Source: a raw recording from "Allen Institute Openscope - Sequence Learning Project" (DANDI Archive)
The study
Head-fixed mice on a running wheel passively watch three 2 s greyscale natural movie clips (A, B, C) while a multi-plane two-photon microscope images four visual cortical areas at two depths each. Random-order sessions come before and after training sessions with the fixed sequence A-B-C. The study asks whether cortical neurons come to predict a learned sequence, and whether this is common to several areas.

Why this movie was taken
It is one recording of many, not chosen for what it shows. It covers repeats 3-13 of 500 at the start of a training session, with no earlier one on record. Awake female mouse 677038 (102 days; Cux2-CreERT2;Camk2a-tTA;Ai93) expresses GCaMP6f in upper-layer excitatory neurons; it brightens when a cell fires. One plane of V1, 273 µm deep. Left: fluorescence, fixed contrast. Right: dF/F against each pixel's median in this clip, 0 to +82%; flickering speckle is noise. 142 frames over 59.25 s (about 0.42 s apart), each averaging 4 raw frames, so brief events are blurred. Pixel 1.19 µm. Clips run back to back without grey: C starts at 0.8 s, A at 2.8 s, B at 4.8 s, each again every 6 s. Mean running speed per 3 s is 39-60 cm/s. Motion-corrected by the authors; no bleaching correction.

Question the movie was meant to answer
Which cells change in brightness, when, and is there any relation to the clips or their order?

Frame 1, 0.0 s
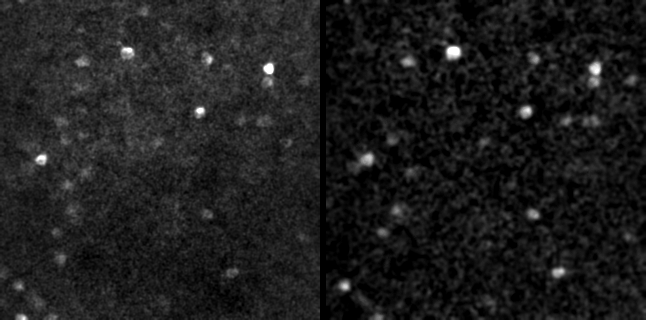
This is a thin sheet of primary visual cortex 273 µm down, probably in deep layer 2/3 near layer 4, where Cux2-lineage excitatory neurons receive thalamic and layer 4 drive, feedback from higher visual areas and local recurrent input, all shaped by inhibitory cells that carry no label here. When a neuron fires, calcium enters through voltage-gated channels and GCaMP6f brightens, then fades over some hundreds of milliseconds, so each soma reports recent spiking rather than single spikes. In other V1 recordings, natural movies drive sparse firing, because each cell answers only to particular features in its receptive field, and running often raises that gain. The experiment asks whether repeating A-B-C adds prediction to this feature-driven response.

The network is already active, about 1.2 s into clip B in a fast-running mouse. Roughly fifteen to twenty scattered somata stand above their own medians, a handful strongly, while most of the tissue stays near baseline, as sparse coding would give. Several cells look like rings, because GCaMP6f fills the cytoplasm and largely spares the nucleus. The strongest cells lie far apart, fitting mouse V1's intermixed tuning. One frame cannot separate responses to B from lingering calcium, running or spontaneous firing; recurrence every 6 s will be the test.

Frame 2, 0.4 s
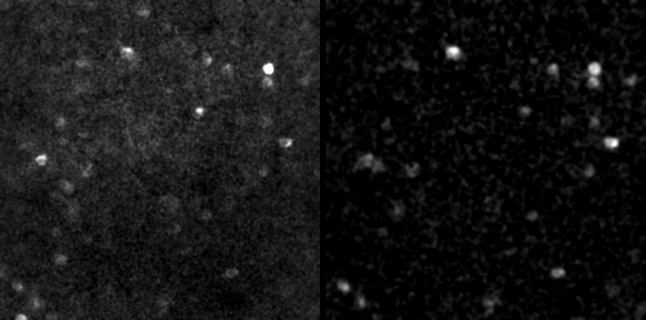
The network is changing which neurons fire while clip B still plays, now about 1.6 s in. A soma near the edge of the field, a faint ring before, is now among the strongest cells, so it probably fired a burst of spikes within this 0.4 s. A second cell, between two already active regions of the upper field, rises more modestly. Meanwhile several neurons fade, most clearly the formerly strong central one and the one well below it.

That fading is about as fast as GCaMP6f dims once spiking stops or slows and pumps and buffers clear the calcium. The adjacent pair in the upper field stays high, which suggests continued firing, though a large earlier calcium load could also linger. Such turnover would be expected if moving features cross different receptive fields in turn, but spontaneous firing or running-related input could also produce it. No clip boundary has passed, so this change is not a response to a transition.

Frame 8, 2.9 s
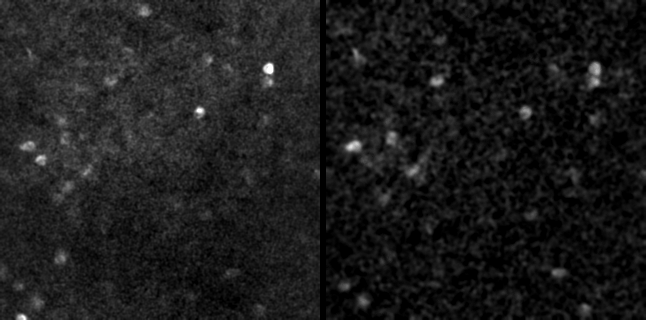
V1 passes activity through a series of different neurons as clip C plays out (0.8-2.8 s) and clip A begins. The strong soma in the upper field is high from the first frame to C onset, so C did not start it, then fades over about a second as calcium clears. The cell near the edge that had just fired dims within one frame, fitting a brief burst. About half a second into C, new somata rise at the top and on the opposite flank; an upper-field group peaks next, followed by cells low in the field. Such staggering would suit C's features driving different receptive fields in turn.

At the A boundary, the central cell that had faded brightens again and the flank cell fires a second time. The whole field also lifts slightly, but the dimmest, least labelled tissue rises with the rest, so most of this is probably screen light reaching the detector rather than calcium in neuropil, the mesh of labelled dendrites and axons. In a second recording of this mouse, standing still, the same clips give the same even pattern. A thin process, probably a dendrite, had lit before the switch. Recurrence at 8.8 s will test A-locking.

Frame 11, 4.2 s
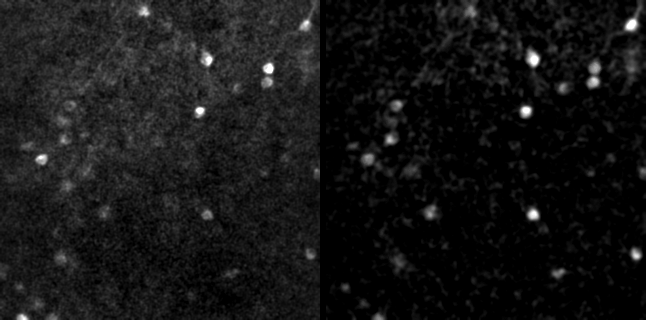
Clip A engages a relay of V1 neurons rather than one burst at its onset. About 0.6 s into A, the central cell strengthens sharply, as do a previously faint soma below it and a flank cell. A second flank cell peaks about 0.4 s later, as a soma near the edge brightens. By 1.4 s, an upper-field cell has climbed over two frames and a corner neuron lights abruptly with an attached process, probably a dendrite carrying spike-evoked calcium.

The flank cells begin fading within a frame, suggesting brief bursts, whereas the central cell and the one below stay high for nearly a second, probably because they keep firing. The central cell was also strong during B, so it is not exclusive to A. The even lift at A onset has gone by 3.4 s, as screen light would, and says little about arousal. The upper-field neuropil is different: relative to the lower field it brightens through 4.2 s, as shared input to, or firing of, many processes there would produce, although slight axial movement could contribute. The order suits changing clip features, but needs the repeat at 8.8 s.

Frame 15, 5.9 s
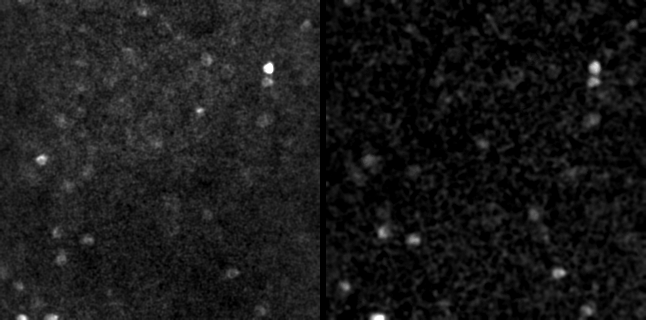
V1 hands activity from the group engaged by clip A to a different, weaker group as clip B begins at 4.8 s. The central and upper-field cells dim sharply by 4.6 s, so their spiking probably slowed near A's end rather than being shut off by B. The cell below the central one fades over about a second and the corner neuron stays high until 5.0 s, suggesting later spiking or larger calcium loads.

In B, the bottom-edge cell strengthens and two neighbouring lower-flank somata light in turn, one faint at 5.0 s and clear by 5.5 s, the other only by 5.9 s. A lower-field cell, weakly active during A, rises again. This stagger suits changing features better than one shared onset signal.

This is nearly the same phase of B as the first frame. The adjacent upper pair is again active, but the central cell, strong then, is near its median, so its earlier firing was not reliably B-locked. One repeat cannot separate tuning from ongoing activity.

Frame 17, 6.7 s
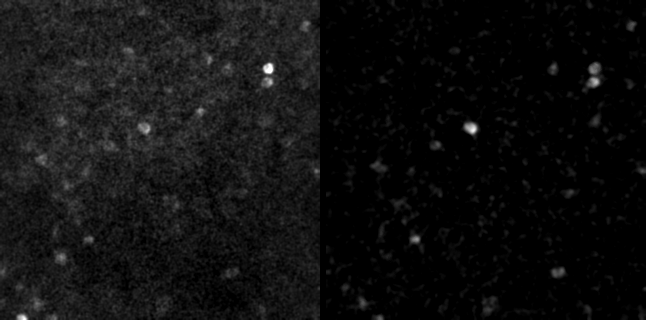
Late in clip B, V1 swaps one set of active neurons for another. A mid-upper soma near its median at 5.9 s rises at 6.3 s and strengthens by 6.7 s, so it probably kept firing. A cell near the lateral edge lights at 6.3 s and is dim one frame later, as a brief burst would be. Neither is simply a repeat of the previous cycle: the soma strong at this phase then lay higher in the field, and the near-edge soma that fired strongly at 0.4 s is another neuron, which now rises only weakly. That weak rise is a first hint of clip-locked firing with variable strength, reflecting late-B features rather than necessarily prediction of C.

Meanwhile the bottom-edge cell and one of the two lower-flank somata fade as calcium clears, while the other and the adjacent upper pair persist. The background drops evenly across the field at 6.7 s, including the dimmest tissue, so less screen light is a likelier cause than weaker shared input. That frame may include the first moments of C, so its changes cannot be assigned cleanly.

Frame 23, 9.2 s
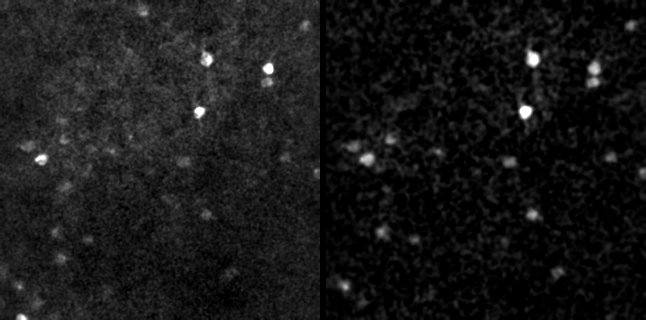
V1 moves through clip C (6.8-8.8 s) with another relay, part of which resembles the first showing. The mid-upper soma active late in B is nearly gone by 7.1 s, as if its spiking stopped near the switch. The corner neuron brightens from 7.1 s and stays high until 8.4 s with its process visible, suggesting sustained firing. It is the cell that fired late in A, so it is not exclusive to A. An upper-field group peaks at 7.6 s, the phase at which one peaked in the first C, supporting but not proving C-locking.

The central neuron fires strongly by 8.4 s and stays high into A, so A's onset cannot have triggered it; late-C features or spontaneous firing are simpler explanations than prediction. By 9.2 s, an upper-field cell fires again and flank and lower-field somata join, fitting A's early recruitment of flank cells. The even background glow again lifts at the A switch, as it did at 2.8 s, and again the dimmest tissue lifts with it, which fits screen light better than an A-onset input to the neuropil.

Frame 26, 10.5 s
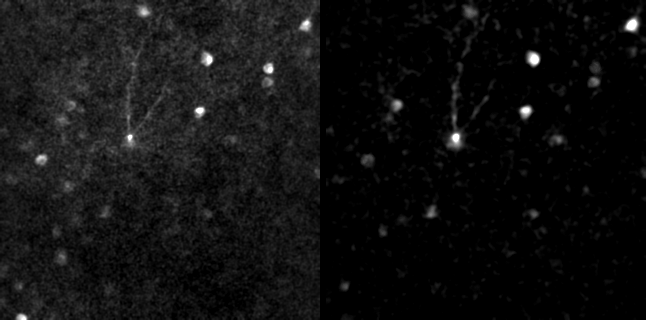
V1 now has one neuron firing strongly enough to load its dendrites with calcium, while part of clip A's earlier relay returns. By 9.7 s, 0.9 s into A, a mid-field soma and two thin processes light within the same frame. The soma strengthens through 10.5 s, so it probably kept spiking. Spikes travelling back into the dendrites would open calcium channels there, but local synaptic or dendritic spikes could contribute, and this sampling cannot show direction. The compact bright spot with a softer halo suggests that a dendrite's base is in focus and the soma partly outside the plane. No such event occurred in the first A, so clip-locking is unsupported so far.

The corner neuron rises at 10.1 s and strengthens by 10.5 s, close to its phase in the first A; this supports A-locking, despite its firing in C. Flank cells fade and a lower-field cell peaks at 9.7 s, again resembling A's first relay. Upper-field neuropil peaks at 10.1 s relative to the lower field, as it did 1.4 s into the first A, so some shared local input may follow A. The even darkening by 10.5 s probably reflects the screen.

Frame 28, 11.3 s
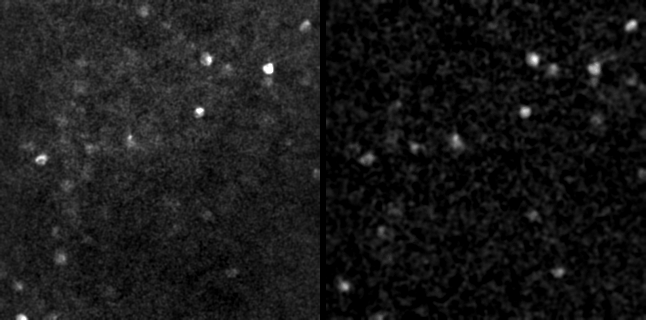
V1 lets most of clip A's activity run down across the switch to B at 10.8 s while a few neurons join. In the cell that lit its processes, one branch is nearly gone and the other has lost about half its signal by 10.9 s, and both are lost by 11.3 s, while the soma fades more slowly. This fits an end to strong spiking: thin dendrites, with more membrane per volume, usually clear calcium faster. The corner neuron also declines, but two strong upper- and mid-field cells stay active, so B does not shut off A's group.

About 0.5 s into B, one member of an upper-field pair brightens as its partner fades, so neighbours need not share drive. A nearby soma and a lower-field cell appear, and a lower-flank cell strengthens. The last resembles lower-flank recruitment in the previous B, modest support for B-locking. The field brightens evenly at 11.3 s, as it did at this phase of the previous B, and the dimmest tissue rises as much as the cell-rich part, so this is probably screen light rather than shared input.

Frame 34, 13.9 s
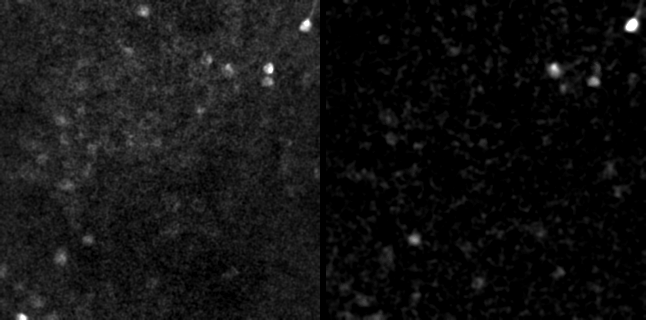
V1 moves from a brief late-B burst of firing into clip C (from 12.8 s), where parts of the earlier C response return. One second into B, a flank soma near its median lights strongly within one frame, then dims in steps and is gone by 13.4 s, as GCaMP6f decays after a burst. At 12.2 s, several cells on the opposite flank brighten together, including the near-edge soma that fired at 0.4 s and the edge cell that flashed at 6.3 s. Most are dim a frame later. Repetition at the same phase makes some late-B locking plausible.

About 0.6 s into C, the corner neuron fires strongly and its process lights by 13.9 s, as in the last C; an upper-field soma strengthens alongside it, near the phase when a group there peaked in both earlier Cs. This strengthens the case for C-related drive, though not prediction. Two nearly touching somata diverge across the switch, one fading while the other holds. A lower-field cell stays active throughout, so firing is not all clip-bound. The whole-field dimming at 12.6 s follows late B as before and is probably screen light, so it is no sign of falling input.

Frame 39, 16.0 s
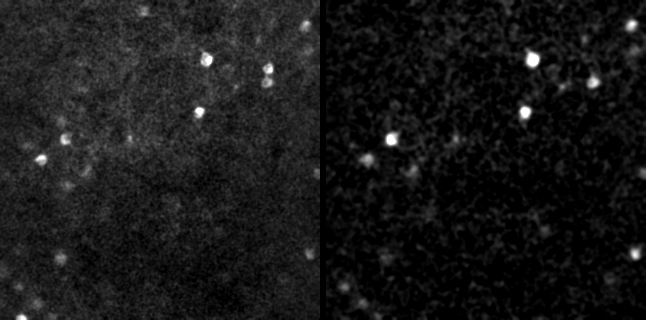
V1 falls quiet late in clip C, then rebuilds a staggered relay after clip A begins at 14.8 s, the strongest evidence yet for A-related firing. By 14.7 s only the corner neuron stands well above its median, and it dims further to 15.5 s before partly recovering. About 0.3 s into A, the central soma lights within one frame and stays strong through 16.0 s, so it probably kept spiking. One flank cell rises with it and peaks at 15.5 s; a second, faint then, is strong at 16.0 s. An edge soma also builds, and an upper-field soma fires abruptly at 16.0 s.

The flank-then-edge-and-upper-field order resembles the first A, as successive movie features driving different receptive fields would produce. A prediction signal is not needed, and shared running state cannot easily explain the stagger. At 15.5 s the dendrite-loading cell lights again, at the same spot and with both processes, but weakly: about a third of its earlier compact-spot signal and half of its dendritic signal. A second event near the same phase of A hints at a drive that is related to A but varies in strength.

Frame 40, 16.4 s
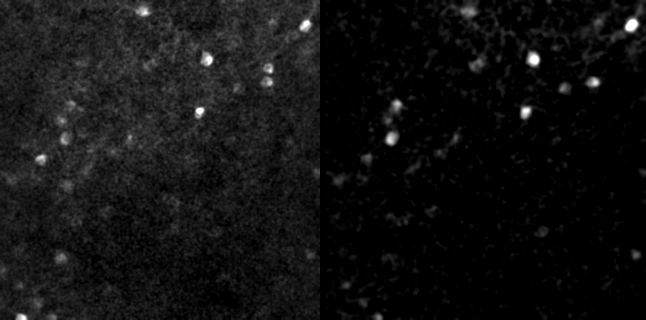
V1 carries the relay into late A, about 1.6 s in, and the corner neuron fires on cue for the third time. It strengthens sharply here with its attached process faintly visible; it was also strong about 1.4 s into the first A and 1.7 s into the second. Three matching phases make A-related drive likely for this cell, although its firing in C shows it is not exclusive to A. A feature shared by both clips could explain that without prediction.

Other neurons turn over around it. Near the sustained flank cell, a neighbouring soma rises clearly and another weakly, while a ring-like upper-field soma and one at the top edge also join. The edge soma that had been building dims within one frame, as after a brief burst, whereas the central cell stays high, probably still spiking. The field darkens evenly, as at this phase of both earlier As and probably with the screen, but upper-field neuropil stays raised against it. That local rise also accompanied late A twice before, which suggests regional input or firing rather than global arousal.

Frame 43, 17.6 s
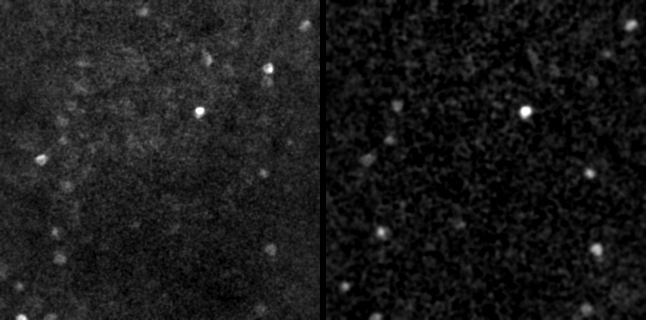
V1 lets clip A's group decay across the switch to B at 16.8 s, then recruits a new scattered group about 0.8 s into B. The upper-field soma that fired late in A is already fading at 16.8 s and gone by 17.6 s, and the corner neuron dims more slowly, probably after a larger calcium load. A flank soma peaks around the switch and then fades, so neither clip can claim it. Beside the fading upper-field cell, another soma flashes only at 17.2 s, as after a brief burst.

By 17.6 s, a lower-flank cell, two somata on the opposite flank and a cell near the bottom have lit within one frame. The same lower-flank cell joined at 0.5-1.0 s in both earlier Bs, so B-locking is now more convincing, without requiring prediction. The stronger opposite-flank soma had not fired in either. The central soma dips at the switch, then fires strongly again, so it is not exclusive to A. The background rises evenly, as in earlier Bs, probably from screen light; it carries no evidence of shared input.

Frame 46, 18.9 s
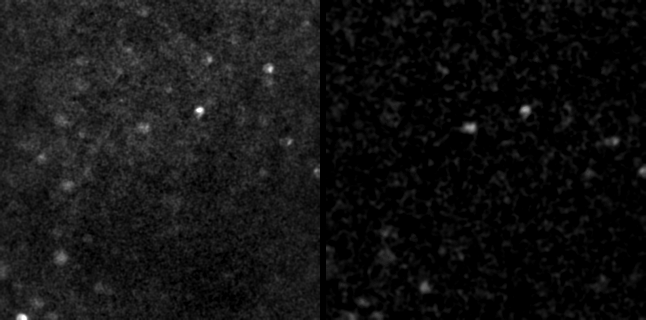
V1 replaces its mid-B group with a late-B group, then lets much of the activity fade as C begins at 18.8 s. The lower-flank cell and one opposite-flank soma dim from 18.1 s, consistent with calcium clearing after their earlier firing, as a soma beside the strong central cell lights and then fades. At 18.5 s, about 1.7 s into B, the near-edge soma, the mid-upper soma and, more weakly, an upper-field soma join. By 18.9 s the near-edge cell has dimmed and the upper-field one is gone, as after brief bursts, while the mid-upper cell holds.

The near-edge soma has now fired late in all four Bs, weakly in the second, and the mid-upper soma fired at this same phase in the second. Late-B locking is therefore likely for the first and plausible for the other. That fits a movie feature better than anticipation of C. The central cell weakens only at 18.9 s, suggesting slower spiking. The even background rise at 18.1 s and fall before the switch match earlier Bs and are probably screen light, not shared neuronal input.

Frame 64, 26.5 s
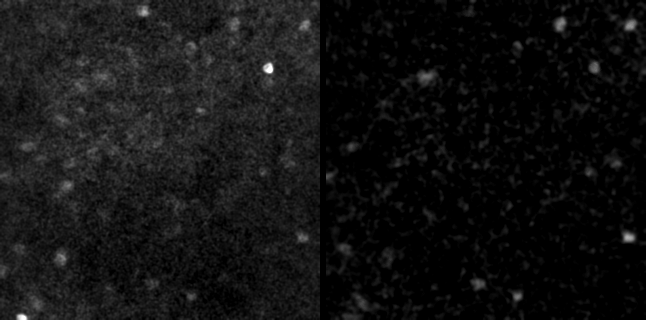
V1 becomes quieter in this stretch, although the mouse keeps running at about the same speed. Eight or more traced somata usually stood clearly above their medians earlier; now it is often three to six, and several lower-field and upper-field cells that had stayed raised since the start settle to their medians by about 20 s. Adaptation to repeated clips or a slow state change could do this, but axial drift remains possible.

The clip relay survives. At 21.4 s, 0.6 s into A, the central soma and two flank cells are strong, together with an opposite-flank cell already active late in C. One flank cell is active again 0.4 s into C, so it is not exclusive to A. By 22.7 s, late in A, only a few somata, including the corner neuron, stand out.

At 24.0 s, 1.2 s into B, a lower-field soma is very strong, then fades by 25.2 s as calcium clears. It is the opposite-flank cell that fired 0.8 s into the last B, so it is now a candidate for B-locking. The corner neuron, near its median at 20.2 s in C, is strong with its process early in the next C, so its C response varies.

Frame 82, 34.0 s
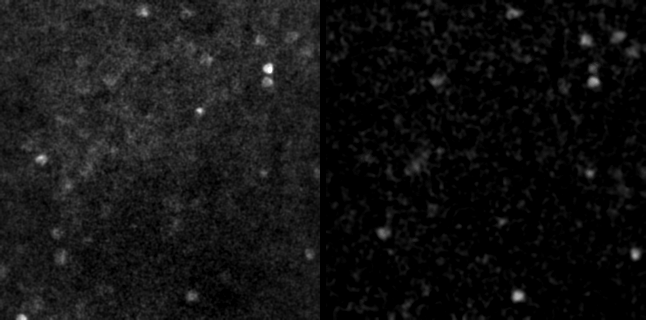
V1 brings back part of the same group when clip A returns, in the two As that start at 26.8 and 32.8 s. A bottom soma and a lower-edge soma are strong 0.9 s into one A and 0.8-1.2 s into the next. The lower-edge cell also fired about a second into the first and third As, so A-locking is likely though not on every showing. A neighbour of it is active late in C both times, before the edge cell appears, as successive movie features reaching different receptive fields could explain. The bottom cell is already strong before the second switch, so A's onset need not trigger it.

The central soma fires within 0.5 s of both onsets, less strongly and more briefly in the second, so the response keeps its timing while its strength varies. A faint process beside a soft spot in the first A, and a diffuse patch in the second, may be a dendrite or out-of-focus cell.

One second into B, the lower-field soma fires for the third B running, good evidence for B-locking. The evenly raised background late in B is probably screen light. Repetition favours tuning; it does not show prediction.

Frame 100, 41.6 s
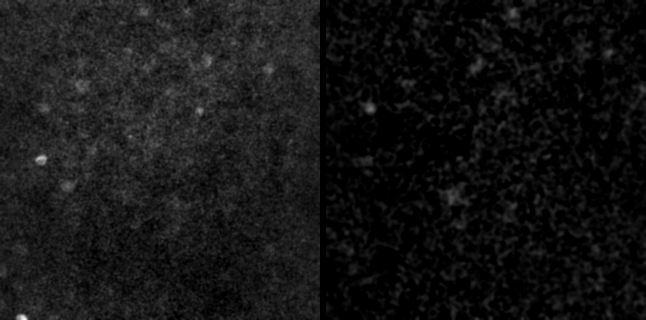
V1 follows the clips through fewer cells now. About 0.9 s into B at 35.7 s, the lower-field soma fires strongly for the fourth B in a row with a mid-field partner, then by 37.0 s no traced soma stands clearly above its median, despite steady running.

The seventh A (from 38.8 s) recruits a partly different group. At 39.1 s, two adjoining flank somata are strong with cells at the near edge. One of the pair is already active 1.0 s into C, so A's onset cannot have started its firing; a feature of C or spontaneous spiking could. The pair weakens by 40.3 s and is gone by 41.6 s. The flank cell of earlier As joins at 39.5 s and the central soma weakly. The bottom and lower-edge somata, strong in the last two As, do not respond clearly. An upper-field soma with high standing fluorescence stays bright through B, then sinks below its median by 39.1 s.

Around B onset another flank soma, silent in earlier Bs, lights and peaks at 41.2 s. The lower-flank cell is absent, weakening its B-locking. Such variability fits stimulus drive gated by ongoing network state; prediction remains untested.

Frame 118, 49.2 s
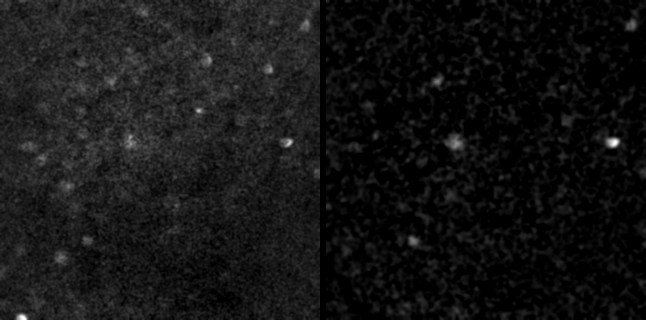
V1 is nearly quiet 1.3 s into C, then recruits A's early group strongly 0.6 s into the eighth A (from 44.8 s). Two neighbouring flank somata light again, and the dendrite-loading cell returns: its processes are already clear at 45.4 s while the compact spot is modest, and all peak together at 45.8 s. The processes wane by 46.6 s, brighten again at 47.1 s, just after B begins, and vanish by 47.9 s, while the spot peaks at 47.5 s and then fades over more than a second. At least two bouts of spiking would explain this, the second falling in B. Calcium signals also rise and fall more slowly in the soma than in dendrites of deeper V1 neurons [PMC6974354], though local dendritic spikes could contribute and the sampling hides direction. Strong firing early in A, as at 9.7 s and weakly at 15.5 s, makes an unreliable A preference plausible.

The flank soma that lit at the last B onset fires again 0.3 s into B. Late in B the near-edge soma gives one of its strongest responses, at 48.3-48.7 s, and is still fading at 49.2 s in C. It has fired at this phase in most Bs, so B-locking is now well supported. Neither requires prediction.

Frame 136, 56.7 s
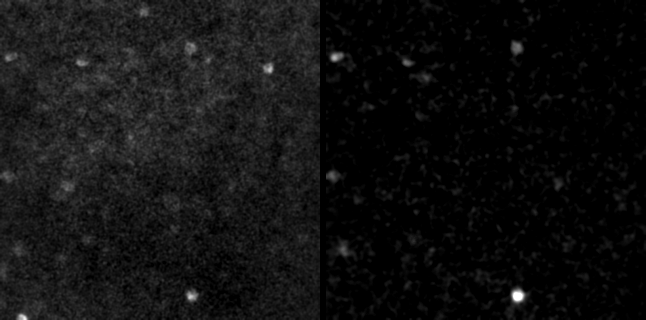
V1 recruits one bottom soma late in two successive Cs, before A starts. It is strong at 50.4 s (1.6 s into C), strongest 0.9 s into A, fades across B, and is strong again at 56.7 s, just before the switch. Its earlier activity around A onsets fits, so this is probably a late-C-to-A preference. Firing before A could reflect anticipation, but late-C features explain it more simply, and fixed order cannot separate them. A near-edge soma on the opposite side is also active late in both Cs.

In A, the central soma fires at 51.3 s and a soma near the far edge, quiet in most cycles, fires strongly at 52.1 s and is gone by mid-B. At the B switch, a flank soma goes from its median to very bright within one frame and peaks 0.6 s into B, so its firing began around the switch rather than earlier in A. It did much the same at the last two B onsets, good evidence for early-B drive in recent cycles. The lower-field soma returns 1.0 s into B after missing two showings, and the near-edge soma late in B follows it. Mid-C is nearly quiet, so ongoing running alone does not keep these cells active.

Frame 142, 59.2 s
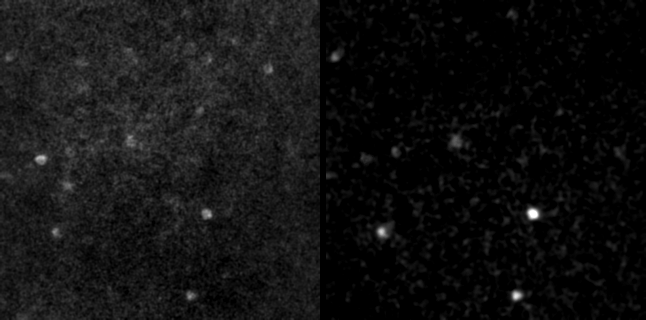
V1 runs clip A's relay once more (A from 56.8 s), and the dendrite-loading cell gives another clear event. Scattered mid-field and flank somata join 0.3 s into A. By 0.8 s this cell's compact spot and two processes have lit within one frame; the spot strengthens at 58.0 s while the processes hold. The processes are almost gone at 58.4 s while the soma stays bright, then fades to a faint halo by 59.2 s, as expected if a burst ended and thin dendrites cleared calcium first. Strong events beginning 0.6-0.9 s into three As, and a weak one at 15.5 s, now make an A preference likely, though missing responses in most others show it is unreliable.

An upper-corner soma, dim early in A, fires late in it, and the bottom soma stays high from late C before weakening in B, supporting its late-C-to-A preference. The lower-flank soma starts in A and persists. The flank soma that had fired at the last three B onsets stays quiet 0.5 s into this one, while a neuron last strong in early As lights abruptly. The field darkens evenly late in A, as it has in each cycle, most likely screen light. Fixed order still cannot separate features from prediction.

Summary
Upper-layer V1 excitatory neurons, driven by thalamic, layer 4, recurrent and feedback input and restrained by unlabelled inhibitory cells, code this movie sparsely. Each neuron fires in bursts, admits calcium, then dims as calcium clears, and activity passes among scattered somata with each clip. Early A engages the central soma in all ten As, at varying strength (34-80%), and a flank cell in most; a lower-edge soma fires about 1 s into five. Mid-B recruits a lower-field soma in five Bs (17.6-53.8 s), and a near-edge soma fires late in most Bs, at 8-95%. One cell loads its dendrites strongly in three As (9.7-10.5, 45.4-47.5, 57.6-58.0 s) and weakly in a fourth (15.5 s). The network also quiets: about eleven traced somata are clearly active per frame in the first 10 s, but only four to six after 20-30 s, although running holds at 50-59 cm/s until about 51 s. An even background glow follows the clips too, but adds equally to dim and bright tissue, so it is probably screen light; only a smaller upper-field rise late in most As looks like neuropil.

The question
Largely yes for the clips. Scattered neurons brighten for under a second to several seconds, and 58 of 93 traced regions repeat their timing from cycle to cycle beyond chance (about five expected), after local background is removed. The best cases are the early-A flank cell, the near-edge late-B soma, the lower-edge A soma and the lower-field B soma. Others are partial: the corner neuron late in A (strong in the first three, then fading) also fires in C, and a flank soma joined three B onsets (41.2, 47.1, 53.4 s) after ignoring earlier ones. Precise timing with variable gain is also known for V1 responses to repeated movies across weeks [PMC8397750]. Order is not tested here, since every A follows C. In a random-order recording of the same field the next day, mouse still, the mid-upper late-B soma and the lower-field soma fired in B, whether after C, grey or B, but not in A, C or grey. For these two, clip features suffice. Most other cells were silent there, so prediction elsewhere stays open.

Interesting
1. The dendrite-loading cell's processes light with or before its full somatic peak and fall first: they are almost gone within about 0.4-0.8 s of each burst's end, while the soma takes over a second. In the second event they brighten twice, the second time in B. Back-propagating spikes are likely; local dendritic spikes remain possible. I am confident of the pattern, not the mechanism. Fast imaging of soma and dendrite together, with dendritic NMDA-receptor block, would test this.

2. The number of active somata more than halves, and several cells raised from the start settle near 18-20 s. Adaptation to repeated clips could explain it. Sampled somata that showed no firing stayed almost as bright, which argues against bleaching or large focus loss, but slow axial drift or a state change is not excluded. My confidence in a real decline is moderate. New clips after repetition, with a calcium-independent label, would show whether firing recovers.

3. While many cells fade, the bottom soma recurs from 26 s around late C and A, and a flank soma begins to answer B onset at 41 s, then misses the last. This could be recruitment through repetition, or ordinary gain variation. My confidence that it is learning is low. All 500 repeats and shuffled clips in the same session would separate these.

